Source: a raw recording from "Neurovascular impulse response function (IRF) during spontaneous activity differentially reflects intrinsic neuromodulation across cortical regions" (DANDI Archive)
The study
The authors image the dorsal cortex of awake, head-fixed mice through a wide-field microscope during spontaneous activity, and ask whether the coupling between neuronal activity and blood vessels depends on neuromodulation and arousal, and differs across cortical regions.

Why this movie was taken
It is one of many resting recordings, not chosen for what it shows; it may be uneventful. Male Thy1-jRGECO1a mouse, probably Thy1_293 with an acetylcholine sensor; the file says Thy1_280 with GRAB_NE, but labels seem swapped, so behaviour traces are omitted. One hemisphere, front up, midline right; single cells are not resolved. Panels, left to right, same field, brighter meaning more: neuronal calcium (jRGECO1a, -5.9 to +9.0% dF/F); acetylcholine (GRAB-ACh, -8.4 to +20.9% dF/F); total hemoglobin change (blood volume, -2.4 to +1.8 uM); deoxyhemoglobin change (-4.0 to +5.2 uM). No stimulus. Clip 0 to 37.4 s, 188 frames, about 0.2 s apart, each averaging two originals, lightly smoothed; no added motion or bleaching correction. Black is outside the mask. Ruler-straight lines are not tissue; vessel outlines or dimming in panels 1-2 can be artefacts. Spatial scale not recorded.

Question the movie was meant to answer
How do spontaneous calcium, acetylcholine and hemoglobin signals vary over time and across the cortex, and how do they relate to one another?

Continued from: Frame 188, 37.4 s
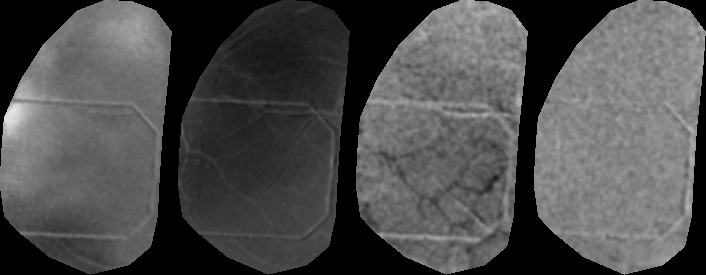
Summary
In awake cortex, firing neurons, neuromodulators and intrinsic vasomotion act together on arterial muscle; veins then carry the result away. Here neuronal activity moved between regions within about a second, including synchronous bursts centromedially (2.8 s), centromedially to anterolaterally (20.0 s), frontally and laterally (28.0-28.4 s), frontally (30.8 s) and laterally (35.2 s).

Acetylcholine changed more slowly and broadly: high near 4, 9 and 15 s, highest near 21 s, then mostly lower, with its minimum at 35.0 s.

Blood volume swung across the hemisphere, usually every three to five seconds, with peaks near 2.8, 8, 11.4, 14, 19.4, 23.2, 27, 30 and 36.3 s and its main troughs near 5.4, 10, 17.4, 22, 24.6, 29 and 34 s. Branching arteries lost blood in most constrictions, while probable veins stayed blood-rich for longer and cleared or filled with deoxyhemoglobin later. Deoxyhemoglobin fell about 0.4 s after volume rose and climbed as inflow slowed, as expected when oxygen supply alternately exceeds and lags use.

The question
The movie answers this partly. About nine-tenths of the acetylcholine and hemoglobin variation is shared by the whole hemisphere, against two-thirds for calcium. Other work describes the same split into local and global hemodynamics, with the global part linked to pupil-indexed arousal [PMC4922613].

Local neurovascular coupling is present nearly throughout. Once the shared swing is removed, regional blood volume follows regional calcium by 0.8-1.0 s (r 0.46; chance at most 0.17), and another recording of this mouse and two other mice show the same delay. The clearest case is centromedial cortex, which holds blood after the 20.0 s burst.

Acetylcholine has no simple lead over the vessels. It usually peaks about 1.4 s after blood volume, although other mice do not show that lag, and it can be high during constriction (10.0 s) or low during dilation (11.4 and 36.2 s). Hemisphere-wide calcium mirrors deoxyhemoglobin almost without delay, and veins darken in it, so part of that shared level is probably absorption. Uncertain sensor identity and missing behaviour prevent causal conclusions from one short recording.

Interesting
1. Neuronal territories alternate between silence and firing in the second half, and acetylcholine steps up by 3-5% within 0.2-0.4 s of several recoveries (24.2, 26.2, 28.4 and 35.2 s). These could be brief arousals that recruit cholinergic axons and cortex together. Confidence: moderate for the coincidence, low for the cause. Test with pupil tracking, axonal recordings and a ligand-insensitive GRAB control.

2. The order of filling follows recent neuronal activity rather than a fixed arterial territory: frontal and lateral cortex fill first after frontal activity (22.6 s), posteromedial arteries first after posterior activity (25.8 s). Confidence: moderate. Test by silencing one region and asking whether the order changes while the hemispheric swing persists; vasomotion at 0.05-0.25 Hz is known in awake mice [PMC12361817].

3. Frontal acetylcholine swings most widely, reaching the ceiling of the displayed range at 21.0 s and its floor near 35.0 s, about twice the posterior range. Denser or more responsive cholinergic input could explain this, as could uneven sensor expression or hemoglobin absorption. Confidence: low to moderate. Test with hemoglobin correction and recordings from frontal cholinergic axons.

